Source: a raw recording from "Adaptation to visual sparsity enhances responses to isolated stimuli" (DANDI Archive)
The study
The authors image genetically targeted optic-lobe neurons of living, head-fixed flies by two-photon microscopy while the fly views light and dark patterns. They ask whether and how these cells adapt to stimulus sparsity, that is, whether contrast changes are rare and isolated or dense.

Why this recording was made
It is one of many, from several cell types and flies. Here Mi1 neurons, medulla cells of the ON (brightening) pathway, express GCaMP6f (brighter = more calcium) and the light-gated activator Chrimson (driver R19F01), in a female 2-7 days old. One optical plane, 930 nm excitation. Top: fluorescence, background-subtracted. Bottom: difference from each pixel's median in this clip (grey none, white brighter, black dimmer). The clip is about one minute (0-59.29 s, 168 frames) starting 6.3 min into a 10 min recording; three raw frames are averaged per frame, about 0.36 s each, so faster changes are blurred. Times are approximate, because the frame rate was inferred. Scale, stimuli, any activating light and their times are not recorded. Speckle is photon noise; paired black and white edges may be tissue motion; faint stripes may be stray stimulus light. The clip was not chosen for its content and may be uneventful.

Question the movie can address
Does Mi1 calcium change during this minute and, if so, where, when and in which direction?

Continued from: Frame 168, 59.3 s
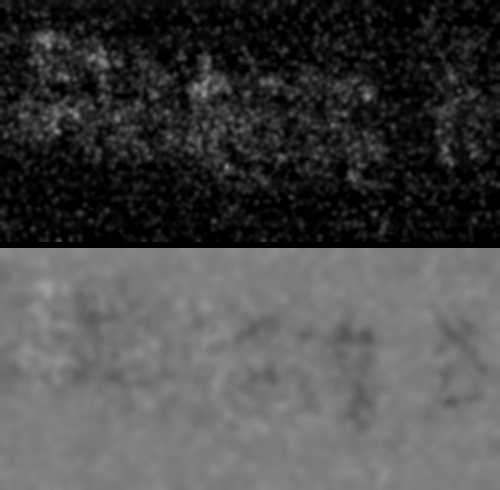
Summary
Mi1 neurons relay brightening through the medulla, roughly one cell per column. In other work, light increments relieve glutamatergic inhibition from L1, with GABAergic inhibition contributing [PMC6845231]; Mi1 depolarises and its terminals excite T4; GCaMP6f reports the accompanying calcium. Here calcium rose and fell repeatedly, often through both arbor bands of a column and the neurites between them. After separate early rises, from about 3 to 18 s the columns rose and fell in step, peaking together near 4.5, 7.1, 9.2, 14.4 and 16 s with lows near 6, 8.2, 9.9, 12.8, 15.3 and 17 s; each column rode on its own slower level, highest in the end column. At 18 s this ended: the cluster surged while the end column drained. From 18.8 to 23.4 s most of the row stayed raised without the end column, which hovered near median and then sank. Afterwards columns acted more separately. The end column stayed low to about 33 s apart from a brief recovery at 31.2-31.6 s, then surged at 34-35 s and at 42.2 s. Peaks then moved roughly toward the cluster by 46.9 s. A broad low from 49.0 s gave way to scattered single-column rises, and almost all cells were near or below median at 59.3 s.

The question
Yes, very probably: Mi1 calcium changed in both directions, across the row and in single columns. The end column is low at 0.0 s and strongly raised at 9.2 s; at 16.7 s it stays raised while its neighbours are low; at 25.9 s one mid-row cell is raised while the end column is low. Opposite changes in separate, recognisable arbors argue against a common focal shift or uniform Chrimson drive as the whole explanation, though a common input could produce the shared part of the first 18 s. The movie answers where, when and in which direction clearly for large changes, but only partly for small deficits and for the end column around 18-23 and 49-51 s, where refocusing contributes. It cannot identify the cause or test adaptation to sparsity, because stimulus times are missing.

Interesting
1. The row's activity changes character at about 18 s. Before it, successive changes in different columns are strongly correlated (mean r about 0.76); after 25 s they are not (about 0.2), and the shared steps are less than half as large. A switch from wide to local stimulation would fit, as would the end of a common drive or state. In a companion Mi1 recording without Chrimson, row-wide pulses about 2 s apart likewise give way to separate column activity, so Chrimson is not needed for such a pattern. The change is fairly certain, its cause is not. Align traces to the stimulus log, and repeat in darkness.

2. The end column often departs from its inner neighbour in level, raised at 16.7 s but at or below median from about 18 to 31 s. They may view differently lit points or differ in input. The difference is fairly certain, though a small focal shift may deepen it around 18-23 s. Map receptive fields, then compare responses in darkness and under uniform flashes.

3. Both arbor bands usually rise together, though deep arbors sometimes seem to lead. Depolarisation may spread through the whole cell, with possible local differences. Joint rises are fairly certain, but the lead may be noise, refocusing or scan timing. Image sparsely labelled single Mi1 cells faster, with a calcium-insensitive marker to correct motion.

